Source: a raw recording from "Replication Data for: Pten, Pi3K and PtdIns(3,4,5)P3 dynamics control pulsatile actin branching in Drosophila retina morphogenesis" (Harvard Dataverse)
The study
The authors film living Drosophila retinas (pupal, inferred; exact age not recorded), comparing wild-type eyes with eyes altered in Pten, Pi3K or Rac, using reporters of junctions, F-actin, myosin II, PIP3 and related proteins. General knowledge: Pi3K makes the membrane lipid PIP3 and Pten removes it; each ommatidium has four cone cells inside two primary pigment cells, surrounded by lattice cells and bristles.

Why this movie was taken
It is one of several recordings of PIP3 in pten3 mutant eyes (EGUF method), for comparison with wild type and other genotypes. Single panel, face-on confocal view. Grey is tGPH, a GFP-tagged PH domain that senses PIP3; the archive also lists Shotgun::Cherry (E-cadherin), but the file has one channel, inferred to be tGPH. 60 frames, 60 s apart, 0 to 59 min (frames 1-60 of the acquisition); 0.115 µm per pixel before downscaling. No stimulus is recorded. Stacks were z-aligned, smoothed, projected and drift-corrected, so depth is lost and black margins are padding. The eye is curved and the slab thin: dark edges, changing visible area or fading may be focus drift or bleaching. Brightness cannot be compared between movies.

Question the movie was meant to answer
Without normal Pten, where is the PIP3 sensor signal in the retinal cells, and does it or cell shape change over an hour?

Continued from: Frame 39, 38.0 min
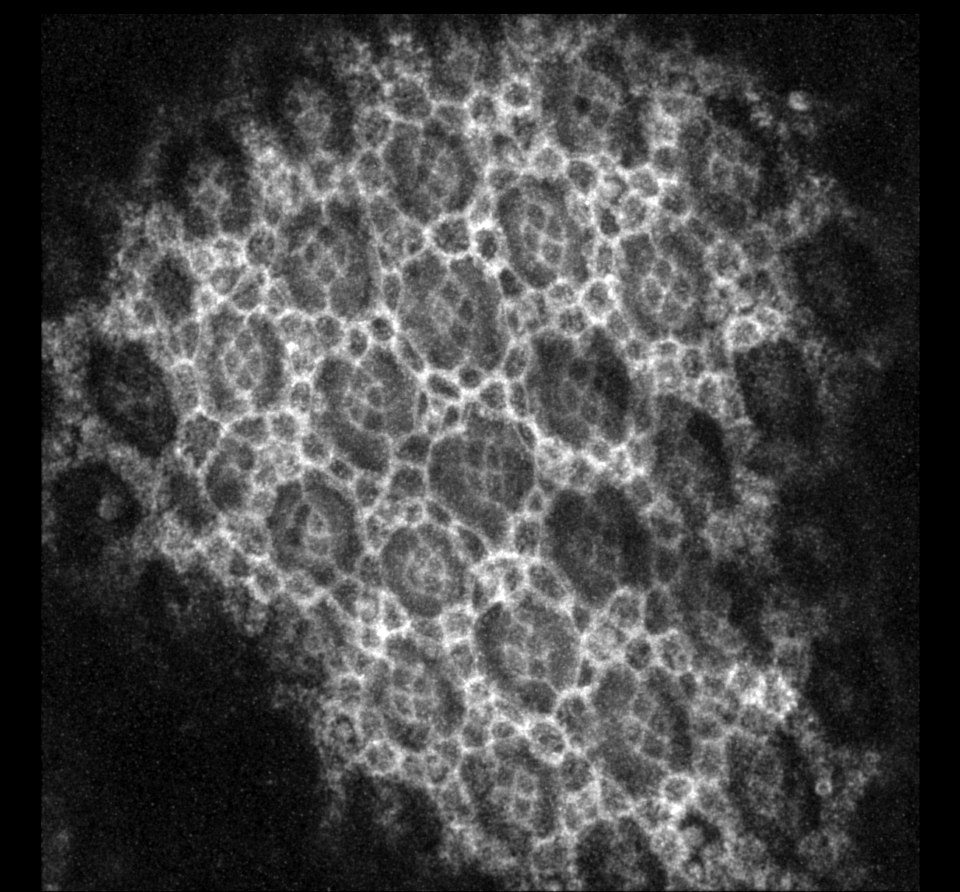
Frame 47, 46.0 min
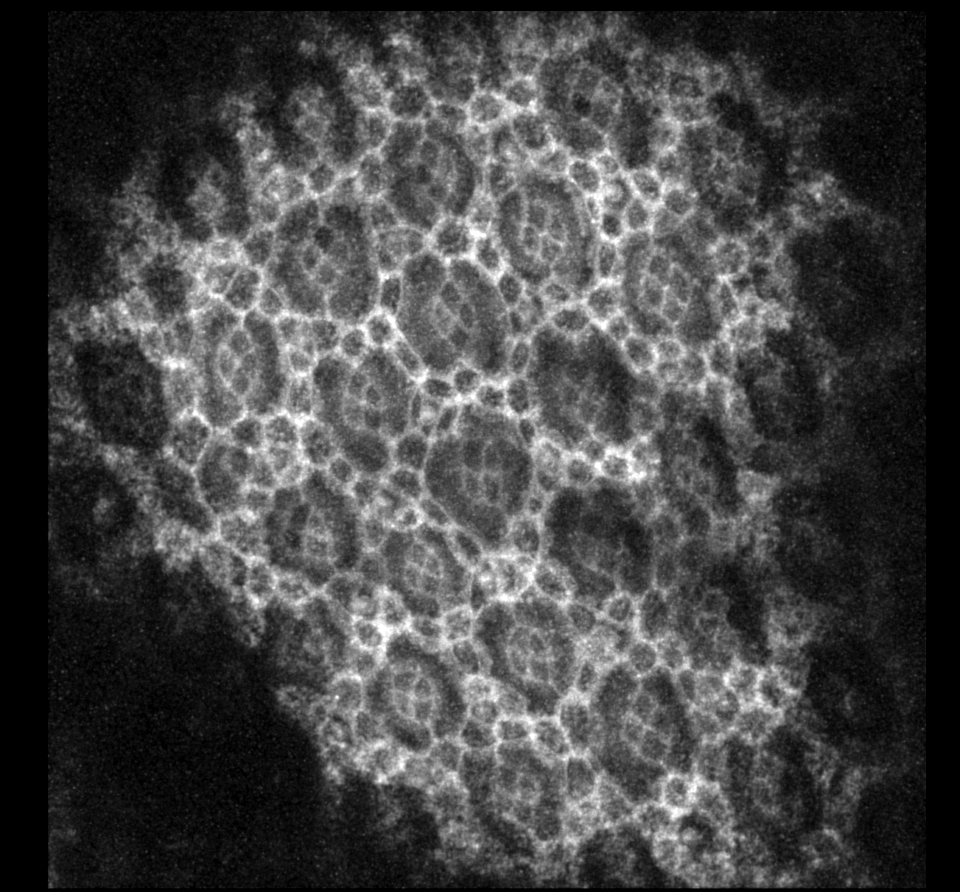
Lattice cells keep exchanging neighbours in the mutant retina. At its centre, the shrinking lattice contact is gone by about 43 min, and the next lattice cell along reaches the same primary pigment cell, so a second lattice-primary contact replaces one between lattice cells. Lower in the lattice, a small group with a bright core, probably a bristle group, meets a large dark-centred lattice cell from about 40 min, parting two other lattice cells. PIP3 sensor marks old and new contacts alike, so the exchanges proceed without an obvious loss of PIP3 there.

The small cell between the upper-central ommatidia continues to narrow slowly. Its rim is thick but no brighter than before, least so near 43 min, and recovers slightly by 46 min, so I see no clear second enrichment.

A lattice cell just above the dim right-central ommatidium enlarges and flattens slightly around 43-46 min. It was more flattened at 22-30 min and rounder between, so its shape fluctuates.

Cone-cell contacts in several units sharpen by 46 min, which fits a deeper cut better than new PIP3. There is no tissue-wide rise or fall and no clear cell loss.

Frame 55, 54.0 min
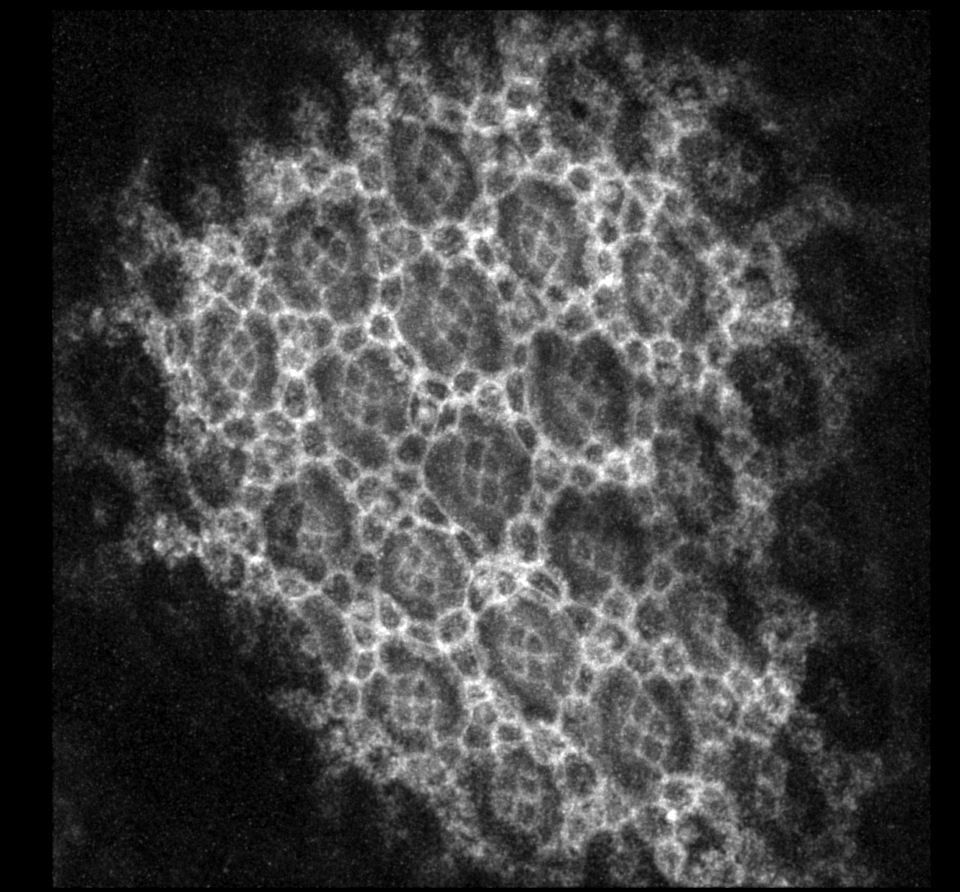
The mutant retina keeps PIP3 sensor on lattice and cone-cell membranes, with no lasting release into the cytoplasm, tissue-wide pulse or clear cell loss, and the new cell neighbours at its centre stay put. The most recent contact between a lattice cell and the primary pigment cell has more than doubled in length since 46 min, so lattice cells are gaining contact with the primary cell rather than swinging back.

Around 50 min many central lattice cells briefly show darker interiors and crisp outlines, then lose that look within a minute or two. So many cells changing and reverting together points to a deeper section, not synchronized PIP3 turnover or contraction; their outlines otherwise change independently of one another.

By 54 min, cone cells and lattice cells at the upper-left edge have dimmed together, and cone-cell contacts in one upper-central ommatidium have blurred, while the right-central and lowest units show clearer contacts. These opposite changes fit uneven sectioning of the domed eye.

Near the retina's centre, a small lattice-region cell keeps a bright core between narrow, dark-centred neighbours throughout. It is probably part of a bristle group with densely folded or sensor-rich membrane, but a single PIP3 channel cannot identify it.

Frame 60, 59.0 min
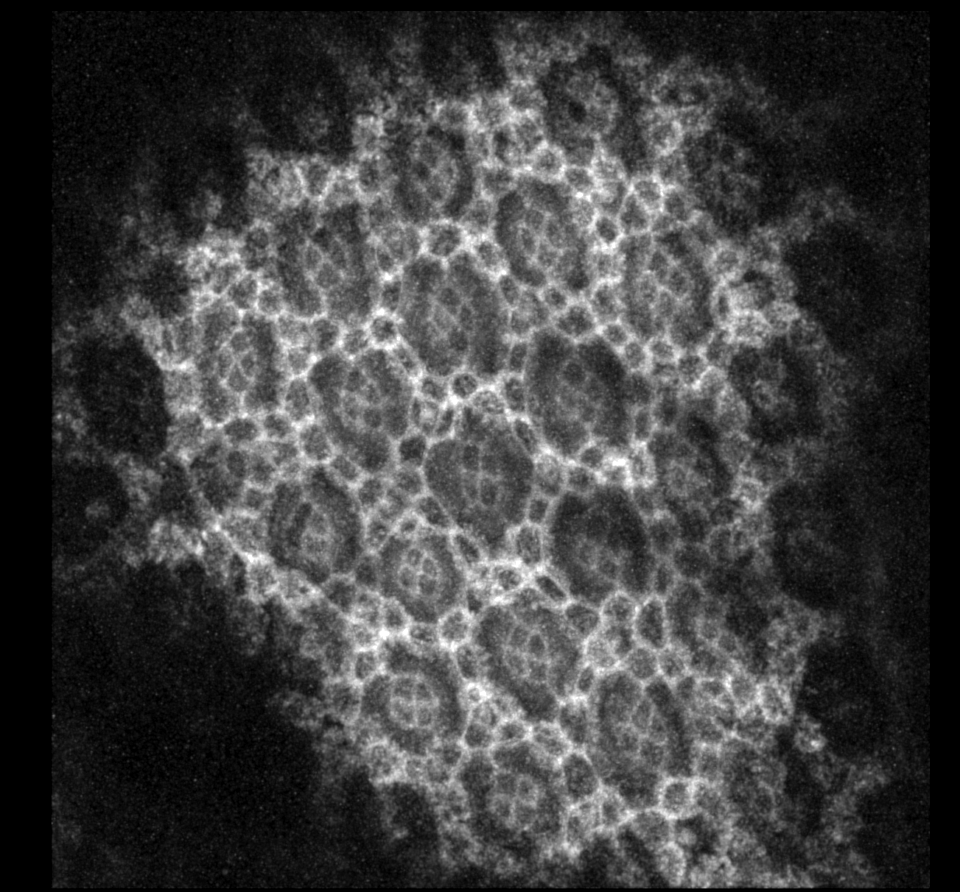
The mutant retina ends the hour with PIP3 sensor where it began, on lattice and cone-cell membranes with dim primary-cell interiors, but with some lattice cells in new positions. The exchanges at its centre persist to the last frame, as does the one beside the probable bristle group, so these are lasting rearrangements. I see no clear cell loss.

Cone-cell contacts that had blurred in the upper-central ommatidium return by 57-59 min, and those in a lower-central unit sharpen, while the uppermost-left unit and its lattice cells become hazier. These opposite changes again fit uneven sectioning of the dome rather than PIP3 turnover.

The small cell between the upper-central ommatidia now has an apical outline a little over half its starting area. Its rim is still brighter than most but at its lowest for the hour, so the cell has shrunk without a repeated or lasting PIP3 rise. The bright core of the probable bristle-group cell remains distinct, about twice as bright as its flanks.

Without normal Pten, sensor thus stays membrane-associated while the lattice remodels. Whether that means excess PIP3 needs a wild-type comparison and a membrane reference.

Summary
In this epithelium, four cone cells sit inside two primary pigment cells, and smaller lattice cells and bristle groups fill the spaces between. Pi3K makes PIP3 at the plasma membrane. Without normal Pten its removal should be impaired, and tGPH binds PIP3 where it is present. From 0 to 59 min the sensor stays on lattice and cone-cell contacts and is dimmer over primary cells. I see no tissue-wide pulse, lasting release into the cytoplasm or clear cell loss.

The lattice itself remodels. At the retina's centre, a contact between two lattice cells halves by 16 min, collapses into a four-way vertex by about 19 min, and opens at 32-33 min as a new contact between a lattice cell and a primary cell. A second exchange follows beside it by 43 min, and another beside a probable bristle group at about 40 min. All persist to the end. A small cell between the upper-central ommatidia shrinks to a little over half its apical area, mostly after 22 min; its rim is bright from the start and peaks only modestly near 32 min.

Many cells sharpen or dim together at 3-4, 16-17, 35-38 and 50 min, best explained by the slab cutting the domed eye at different depths.

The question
The movie answers this partly. The sensor outlines lattice and cone cells throughout, and grainy patches at the margin suggest that it also covers apical surfaces. This overall pattern does not change over the hour. Cell shape and contacts do change locally, through lasting neighbour exchanges and one shrinking cell, while individual cell outlines fluctuate independently of each other and of depth jumps. Nothing here ties these changes to PIP3 turnover. Whether Pten loss raises PIP3 cannot be judged from this movie alone. Two wild-type recordings from the same dataset offer a pointer: there, the sensor is weaker over the cone-cell cluster than over the primary cells around it, whereas in this mutant eye, and in a second one, it is stronger. That fits extra PIP3 in cone cells, though age and depth were not matched and a membrane reference is lacking.

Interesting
First, two of the exchanges trade a contact between lattice cells for one with a primary cell. In wild-type eyes, lattice cells sort into single file by maximizing contact with primary cells (PMC1950886), so sorting may still be under way here. The crowded lattice is not special to this eye, since the wild-type recordings are crowded too. I am fairly sure of the exchanges and unsure whether Pten loss changes their rate. Counting exchanges in age-matched wild-type and mutant eyes with E-cadherin would test it.

Second, the cone-cell signal reverses relative to primary cells between wild type and mutant. Full-depth stacks with a PIP3-independent membrane marker would show whether PIP3 or membrane area differs.

Third, a dark crescent in one lower-left cone-cell cluster and dark spots in three upper clusters stay in place all hour, each apparently replacing the view of one of the four cone cells. I am sure that they persist and unsure why: those cells may be recessed or carry less sensor. Depth reconstruction with a junction marker would test it.

